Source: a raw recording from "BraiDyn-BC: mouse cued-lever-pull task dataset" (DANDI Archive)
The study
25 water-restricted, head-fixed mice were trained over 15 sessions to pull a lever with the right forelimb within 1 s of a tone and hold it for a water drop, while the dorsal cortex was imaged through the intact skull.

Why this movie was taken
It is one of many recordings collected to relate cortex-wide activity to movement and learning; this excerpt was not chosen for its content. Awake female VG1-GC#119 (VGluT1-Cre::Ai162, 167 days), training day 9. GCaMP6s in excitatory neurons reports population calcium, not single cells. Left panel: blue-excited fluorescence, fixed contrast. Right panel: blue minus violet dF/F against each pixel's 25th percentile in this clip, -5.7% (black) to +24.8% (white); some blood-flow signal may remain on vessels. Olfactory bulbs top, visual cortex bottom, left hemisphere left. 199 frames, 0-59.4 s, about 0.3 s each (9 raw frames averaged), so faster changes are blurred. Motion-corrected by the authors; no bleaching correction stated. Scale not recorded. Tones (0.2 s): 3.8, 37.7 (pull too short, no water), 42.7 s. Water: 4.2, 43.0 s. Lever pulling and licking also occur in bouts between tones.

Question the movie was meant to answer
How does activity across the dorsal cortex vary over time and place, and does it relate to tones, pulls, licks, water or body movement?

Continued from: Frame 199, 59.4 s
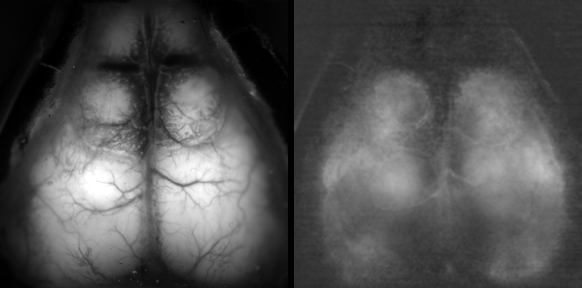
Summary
Excitatory populations across the mouse's dorsal cortex alternate between brief quiet and bilateral sensorimotor bouts, and every bout overlaps recorded lever pulling and licking. Callosal fibres probably help to couple the hemispheres, although bilateral activity can persist without them (PMC6510533). GCaMP6s reports pooled calcium and lags the spiking when it stops. An opening bout ends by about 1.5 s. After the first tone, retrosplenial cortex rises at 3.9 s; from 4.2 s pulling, licking and water come together, and central sensorimotor cortex stays active until about 10 s. Self-initiated bouts without tone or water follow at 11.7-16.5, 17.4-21.3, 23.1-24.6 (weak), 26.4-28.5 and 30.6-36 s. The tone with a failed pull (37.7 s) is followed by a lateral frontal surge before the movement, then a broad bout peaking at 39.3-39.6 s. The second reward (43.0 s) accompanies about six seconds of activity that is really two actions, with a slump at 47.7 s. Shorter bouts begin at 51.0, 55.2 and 58.5 s, the last unfinished. Frontal cortex often withdraws before central and visual cortex, fitting motor drive that ends before bodily feedback. Between bouts lateral cortex falls below baseline, sometimes with retrosplenial and medial frontal cortex raised.

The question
Yes for movement, only partly for cues and reward. Bouts need neither tone nor water (11.7, 30.6, 51.0 s), but each goes with pulling and licking, and its length follows the pulling (r about 0.96 over ten complete bouts). The long rewarded responses are thus accounted for by longer action; two rewards cannot reveal a separate water signal. Pulls and licks partly separate at 31.5-34.3 s, when pulling and the strongest body movement continue without lick contacts: central cortex exceeds 18% and right visual cortex reaches about 25%, while lateral frontal cortex stays near 1%, against about 8% during pulling with licking. Lateral frontal cortex also fires before action, at 36.6-36.9 s with no detected movement and at 37.8-38.1 s, before the pull and lick at 38.5 s. Tone responses differ: retrosplenial cortex rises at 3.9 s and, as movement starts, at 42.9 s, but not at 37.8 s, so no fixed sound response is shown. Pulls and licks otherwise coincide, and vessel signals brighten with movement, which complicates the midline.

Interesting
1. Retrosplenial cortex, often with medial frontal cortex, is raised while lateral cortex is suppressed shortly before several actions (22.2, 25.5, 30.0 s; also 41.4 s), mostly with little body movement. It gives way when pulling starts, so it may be a still, waiting or preparatory state. I am confident of the pattern, less of its meaning; it is not seen before every bout (absent at 50.7 s). Pupil and face video, the violet channel alone, and many aligned pulls would test it.

2. The olfactory bulbs dip as bouts begin and surge about 0.9 s after the cortex. A similar 0.6-0.9 s lag appears in four other task recordings, three from other mice, so the timing is repeatable. Sniffing suppressed by and resuming after movement is plausible, but slow blood-flow residue is not excluded. Respiration recordings and odour control would help.

3. Right central cortex gains more than the left at 11 of 12 pull onsets, although the right forelimb pulls the lever. A later session of this mouse shows only a weak tendency, and another mouse favours the left, so this is not a rule of the task. Left-limb bracing, posture or uneven optics could explain it; confidence is low. Bilateral limb tracking and left-lever training would help.

